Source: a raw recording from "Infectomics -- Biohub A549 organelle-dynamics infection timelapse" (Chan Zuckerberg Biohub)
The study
Live A549 human lung adenocarcinoma cells carrying fluorescent reporters were imaged in 3D over time on Mantis, a combined label-free and light-sheet microscope, in three conditions: uninfected, dengue virus (MOI 5) and Zika virus (MOI 5), with 81 fields per condition.

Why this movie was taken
It is one of the uninfected control fields (well B2, no virus or vehicle added), made for comparison with the infected wells. Left: fluorescence, green = CAAX-mScarlet (plasma membrane), magenta = H2B-IFP (nucleus). Right: label-free phase of the same field, one plane. No channel reports infection. 0.260 µm per pixel; 11 frames, 120 min apart, from 5 h to 25 h after the other wells were infected (taking the archive's 'hours post perturbation' as the first frame). Fluorescence is a projection that may not span the whole cell depth, shown with gamma 0.7 and fixed contrast; the brightest parts can saturate. Bleaching, drift and focus are not corrected. Fields of one well can overlap. The field was not chosen for what it shows and may be uneventful.

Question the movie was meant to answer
How do the shape, position, number and membrane and nuclear appearance of uninfected A549 cells behave over these 20 h, as a baseline for the infected wells?

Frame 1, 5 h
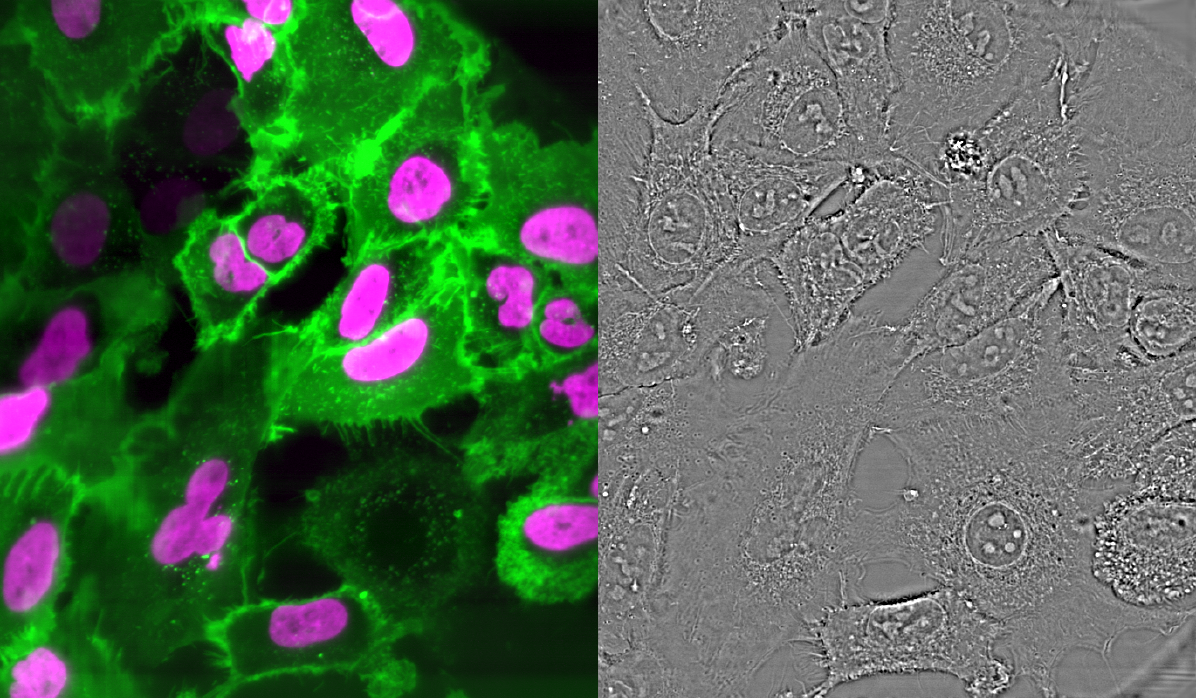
These are A549 cells, an epithelial line from a human lung adenocarcinoma, growing as a patchy, nearly continuous sheet. CAAX-mScarlet is held in the membrane by a lipid tail, so it marks cell borders, protrusions and some internal vesicles; H2B-IFP is built into nucleosomes and shows chromatin. Healthy A549 cells spread, crawl, contact neighbours and divide roughly daily in other cultures. With no virus here, the movie measures how much shape, number and nuclear form vary unaided.

At 5 h most cells are spread and in interphase: nuclei are smooth ovals without condensed chromosomes, and nucleoli appear in phase and as gaps in H2B. Cells overlap or abut along ruffled, membrane-rich borders, while free edges extend fine filopodia or retraction fibres into the gaps. One tight pair is divided by a straight membrane, possibly recent sisters.

The baseline is already uneven. Several nuclei are indented or lobed, and one is multilobed with small fragments, probably from earlier faulty divisions. Reporter levels differ widely; one cell with a clear nucleus in phase has almost no H2B-IFP. A compact granular body, rich in membrane marker but without visible H2B, may be cell remains, and a granular, thicker cell sits at the edge. Such features alone cannot signify infection.

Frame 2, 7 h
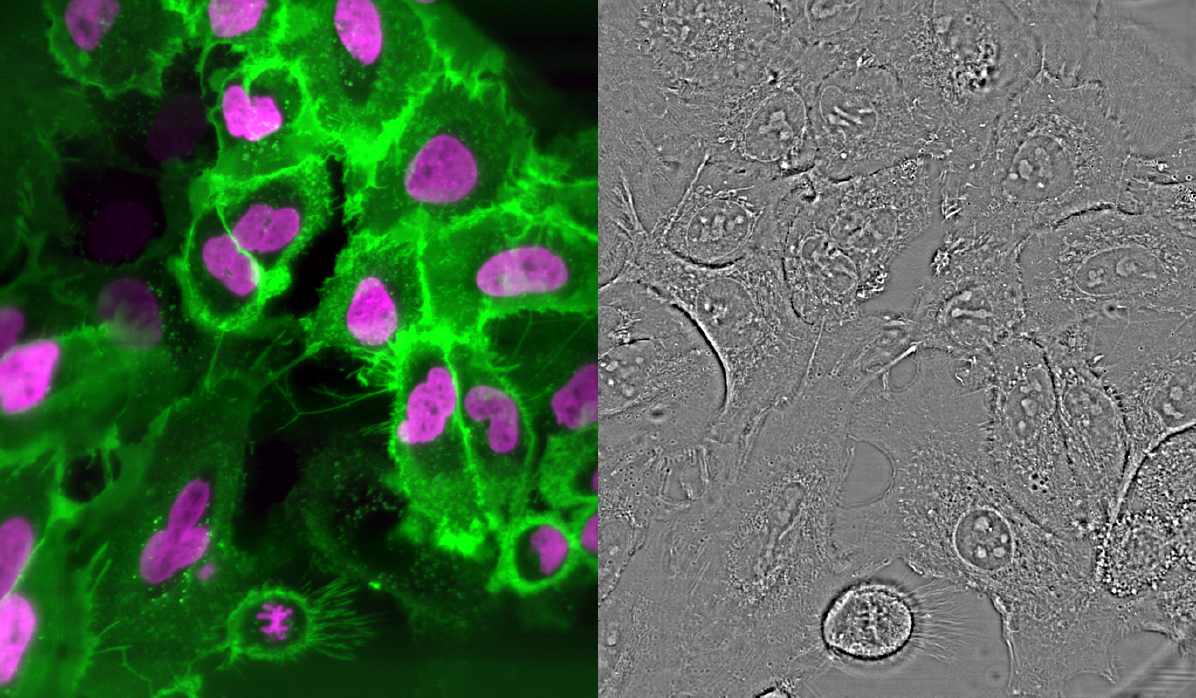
One cell has entered mitosis. The flat, interphase cell near the lower border has, within two hours, rounded up into a sphere with a sharp phase rim, and its H2B has gathered into a compact rosette with chromosome arms pointing outward. That fits prometaphase, or a metaphase plate seen face-on. Mitotic cells generally loosen adhesions while cortical actomyosin tension and internal pressure round them; the long CAAX-positive fibres fanning from one side are probably retraction fibres still tied to the old footprint.

A second cell has very probably just divided. The thick granular cell at the edge held one large nucleus at 5 h; two smaller nuclei now lie there, each ringed by CAAX-rich membrane and joined by a thin H2B thread. That thread is probably a chromatin bridge between sisters whose DNA did not separate fully.

Nearby, a kidney-shaped and a brighter irregular nucleus lie side by side. By H2B level the brighter one is probably the central broad cell's own, so that cell has shifted and narrowed, leaving fine branched strands. The suspected sister pair keeps its straight border, and the multilobed nucleus persists with its fragment.

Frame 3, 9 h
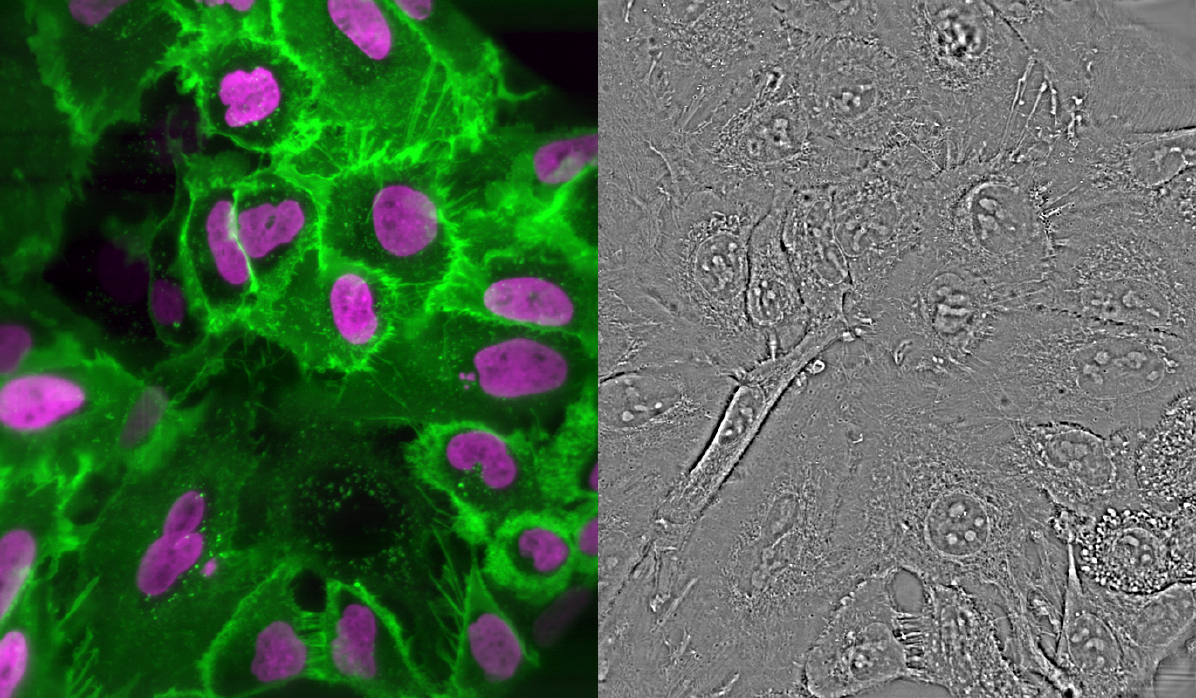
The rounded cell has very likely divided and its daughters are already spreading. At its former site lie two similar cells with separate, decondensed H2B-IFP nuclei of nearly equal signal, and nucleoli visible in phase. Chromosome separation, cytokinesis and nuclear reassembly therefore fitted within two hours, though none was caught directly. Parallel CAAX-rich strands bridge the daughters' facing edges. They are probably retraction fibres or filopodia linking the two as they crawl apart, and no midbody is resolved.

The granular sisters at the edge are still joined by the thin H2B thread although nucleoli are now clear in the fully visible one, so the probable chromatin bridge has lasted into interphase.

The sheet keeps remodelling. The kidney-shaped nucleus remains identifiable, but its partner cannot be followed securely. A cell with a large nucleus and small H2B-positive fragments, probably micronuclei, has moved in from the margin. The slit beside the suspected sister pair has closed as neighbours spread.

Two weak-H2B cells with small nuclei are now narrow and phase-sharp, one a long spindle. They could be squeezing between neighbours, or be sisters of an unseen division, since one larger weak nucleus is no longer found.

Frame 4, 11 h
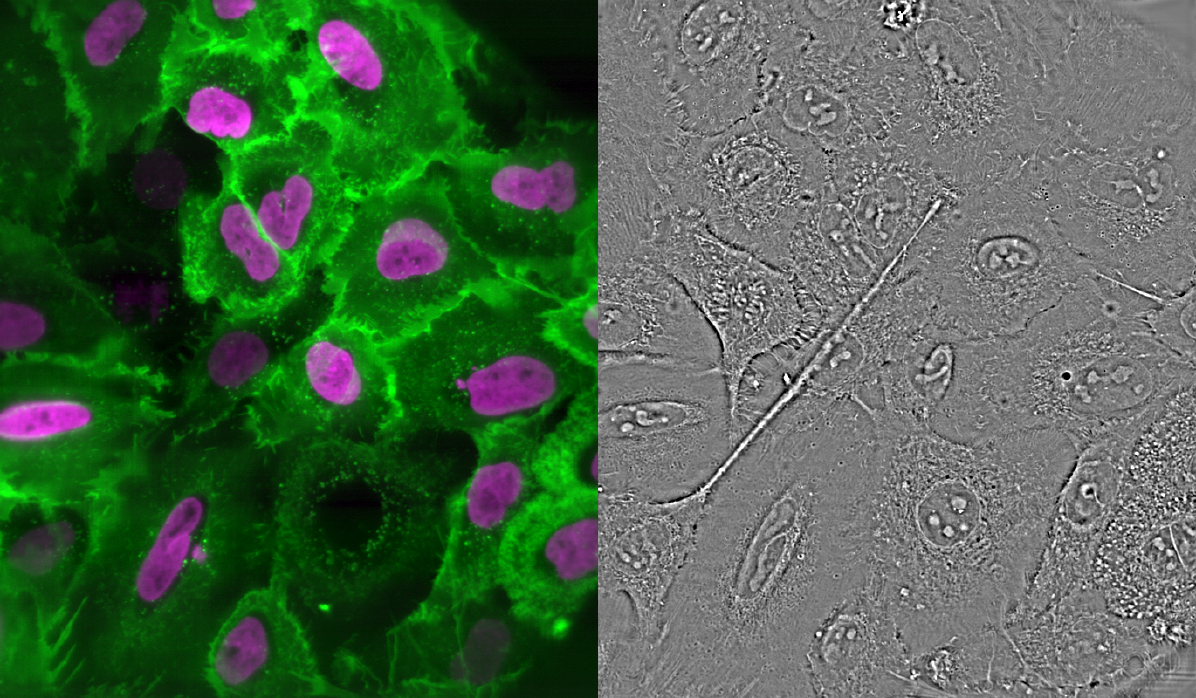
Another cell is in mitosis, one whose weak H2B-IFP makes it easy to overlook. Its chromatin, beside the suspected sisters, has condensed into two linked masses with ragged arms, and phase shows rod-like chromosomes with no nucleoli or nuclear outline. This fits prometaphase or early anaphase with chromatin still trailing between the masses. The cell remains flat and triangular, held to a neighbour by many short strands, so it has condensed its chromosomes without rounding fully.

A very long, straight, phase-sharp process crosses over several neighbours. It has almost no visible CAAX-mScarlet, so it probably belongs to a low-expressing cell, perhaps the earlier spindle. A dim nucleus near its lower end suggests a body that moved there and left a stretched tail, but the far end also lies beyond its 9 h reach, so active extension is possible. A second dim nucleus beneath it keeps this open.

The two central cells have spread and met neighbours along ruffled seams. The suspected sisters keep their straight border although the pair has turned and one nucleus is deeply cleft. One probable daughter from the lower border remains; the other cannot be followed securely. The multilobed nucleus persists.

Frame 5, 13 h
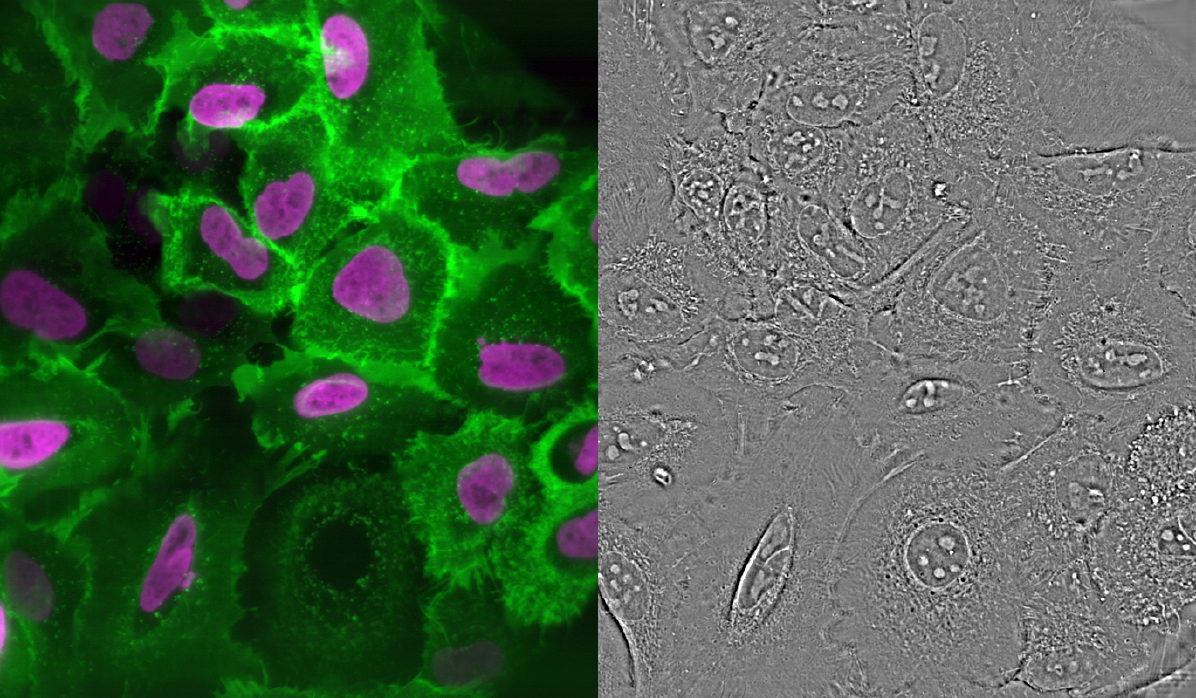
The weak-H2B mitosis has finished. No condensed chromatin remains, and three small dim nuclei with nucleoli now lie around its former site. Two should be its daughters, but another dim cell has joined them, so the pair cannot be named. Nuclear reassembly again took less than two hours.

The long process has mostly collapsed: phase now shows only a short double-edged stretch near its former upper end, while the lower span is gone. Because the surviving part is not at the lower end, the idea of a tail trailing from a body there is weakened. Retraction toward a low-expressing cell beside the sister pair, or breakage, is possible.

The central cell has become broad and polygonal, edged by spiky CAAX-rich contacts, and its nucleus has widened, probably flattened as the cell spread. Its lower neighbour has turned its nucleus and become elongated. The narrow cell beside the granular one has also broadened.

The sisters stay in contact; one nucleus has lost much of its deep cleft, so at least some indentation is reversible. Micronucleus-like fragments persist elsewhere. The identifiable probable daughter is no longer visible and probably crossed the lower border. No mitotic figure or clear death is seen.

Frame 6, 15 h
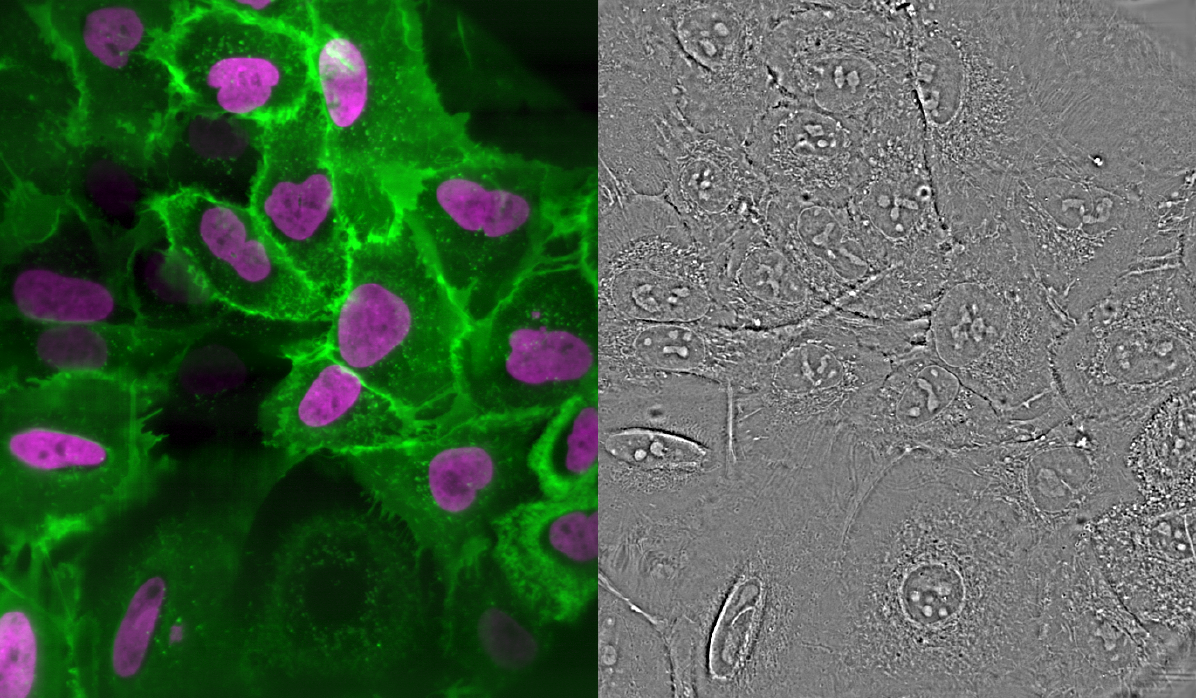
The sheet is trading neighbours while the cell number looks broadly stable. The central cell's body has shifted toward its lower neighbour, and their nuclei now lie close on either side of a CAAX-rich border. That neighbour's nucleus has gone from narrow and phase-sharp to a broad oval with clear nucleoli, probably as the cell flattened.

The left suspected sister has spread into a rounded front, and its nucleus keeps a narrow waist. The other sister's nucleus is now heart-shaped, and a previously smooth nucleus above them is notched. Indentation thus appears as well as relaxes within two hours, consistent with changing cytoskeletal forces on a soft nucleus, though rotation could contribute.

The small weak-H2B nuclei have dispersed. Two carry nearly equal, very low H2B and together about what the dividing cell had, so they are the likelier daughters; the third is clearly brighter. If so, the daughters have already crawled some 50 µm apart. One lies in the space below that looks dark in CAAX, where phase confirms a nucleus.

A small H2B-positive fragment now lies apart from the elongated nucleus it touched at 13 h, probably a micronucleus. No mitosis or clear death is seen.

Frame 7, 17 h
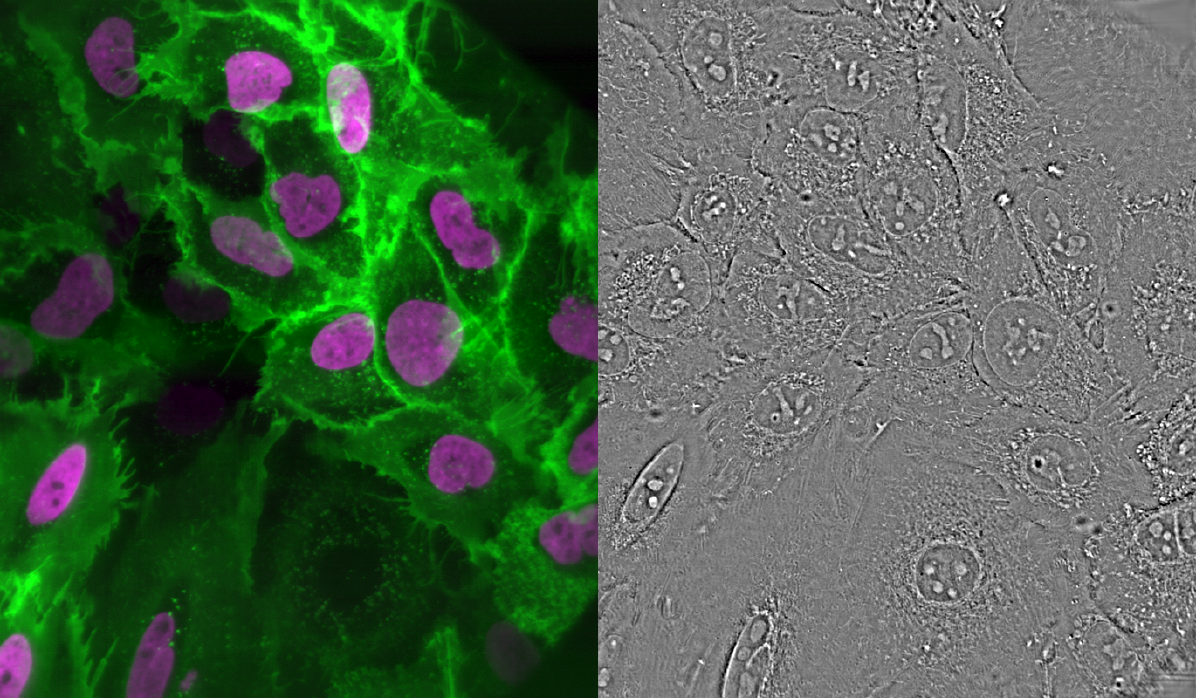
The sheet stays in interphase but keeps turning over its contacts. The central cell and its lower neighbour have swung around each other: their nuclei, stacked diagonally at 15 h, now lie side by side across the same CAAX-rich border, which has turned nearly upright. A shared seam that rotates with its cells suggests they move while adherent, probably pulled by their spreading edges.

Nuclear form again proves reversible. The left sister's narrow waist has relaxed into a long oval with a shallow notch, whereas its partner stays heart-shaped with a central fold. The elongated nucleus at the left margin has bent, and the phase-sharp one below has turned steeply as its cell's fringe of CAAX-positive spikes shifted.

One weak-H2B nucleus looks jagged, but phase still shows nucleoli there, so folding or overlap is likelier than apoptotic fragmentation. The last straight stretch of the long process is gone. The large cell almost lacking H2B-IFP has shifted by about 6 µm, less than half as far as the central pair, and no mitosis or clear death is seen.

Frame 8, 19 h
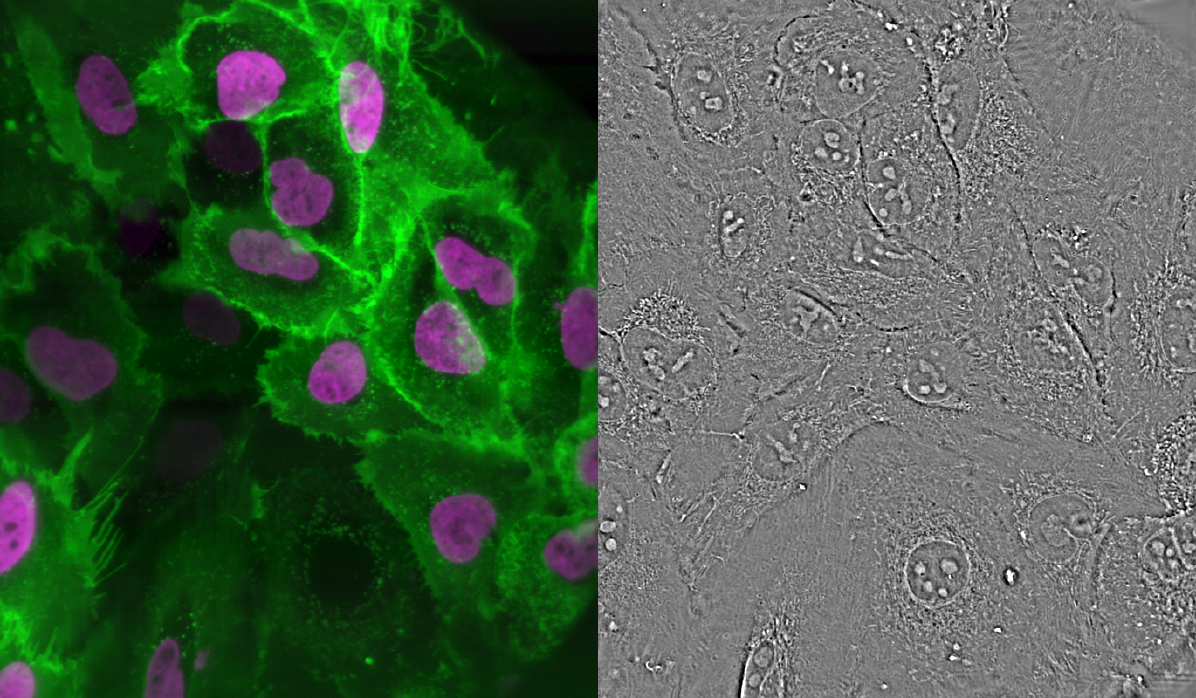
The central cell may be preparing to divide. Its nucleus, the largest clearly measured at 17 h, is now smaller in outline, its H2B-IFP is coarsely mottled, and its nucleoli and rim are hard to see in phase. This fits late G2 or early prophase, when chromatin begins to condense, though crowding could also reshape a nucleus. The dumbbell nucleus across the border keeps its waist.

Cells on the left are moving in tandem. The phase-sharp cell with the elongated nucleus has crawled toward the field's edge, and its short fringe of spikes has become long parallel CAAX-rich strands on the side it left. These are probably retraction fibres, still anchored where the trailing edge peeled away. Its neighbour with the bent nucleus has shifted toward the vacated space and spread a broad, ruffled margin, probably a lamellipodial front. Its nucleus has turned into a wide kidney shape.

The left sister has also advanced, and a shallow waist has returned to its nucleus, so relaxation at 17 h was partly temporary. The central cell and its lower neighbour are pulling their nuclei apart.

The jagged weak-H2B nucleus now looks smoother and keeps its nucleoli, further weakening apoptosis. No cell has fully condensed chromosomes.

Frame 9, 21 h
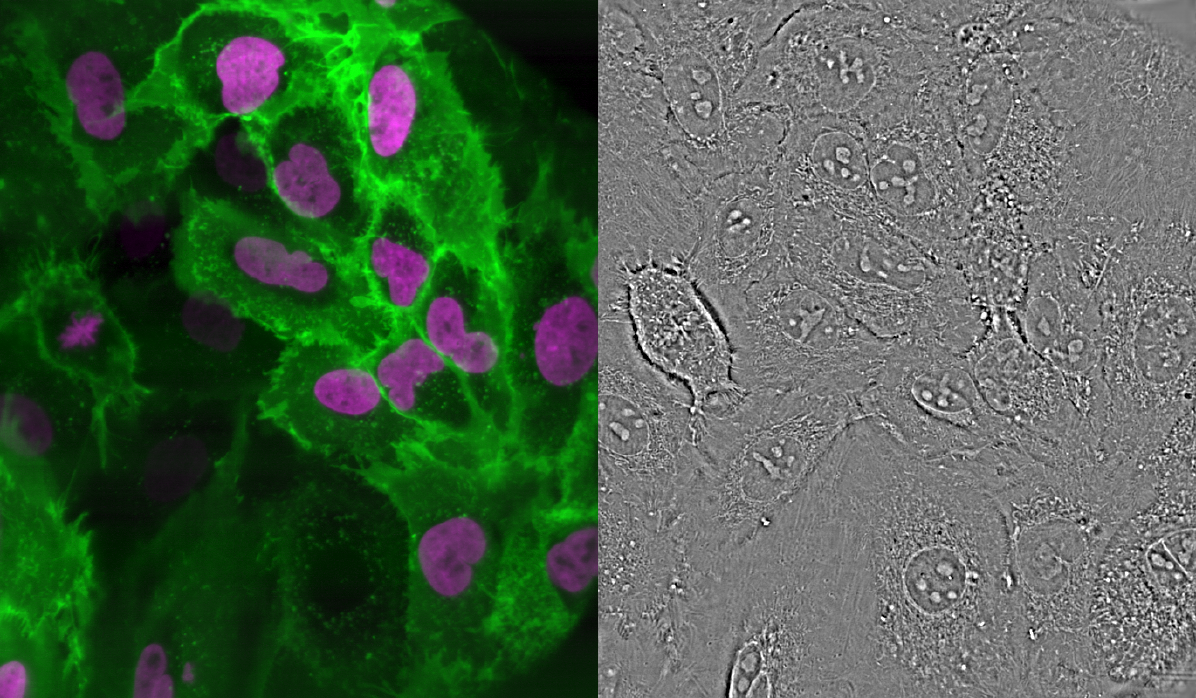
Two cells are dividing or have just done so. The cell that at 19 h had a broad ruffled margin and a wide kidney-shaped nucleus has pulled in to a narrow, thick body with a sharp phase rim. Its H2B-IFP is now a compact cluster with ragged arms, and no nucleoli remain in phase, which fits prometaphase or early metaphase. The CAAX-rich strands it has left are probably retraction fibres. It is still elongated, so rounding may be incomplete. Spreading and a deep nuclear indentation did not prevent mitotic entry.

The central cell, mottled at 19 h, has very probably completed a division unseen. Its single nucleus is replaced by two smaller angular ones with similar H2B content, in thick granular cells that face each other across a narrow phase-bright junction, perhaps a cytokinetic bridge. The other neighbouring nuclei remain accounted for, so arrival of an outside cell is less likely. Angular, lobed outlines are common while daughter nuclei re-expand. The dumbbell-shaped nucleus beside them has bent further, consistent with crowding.

The elongated nucleus at the left margin has left the field. No clear death is seen.

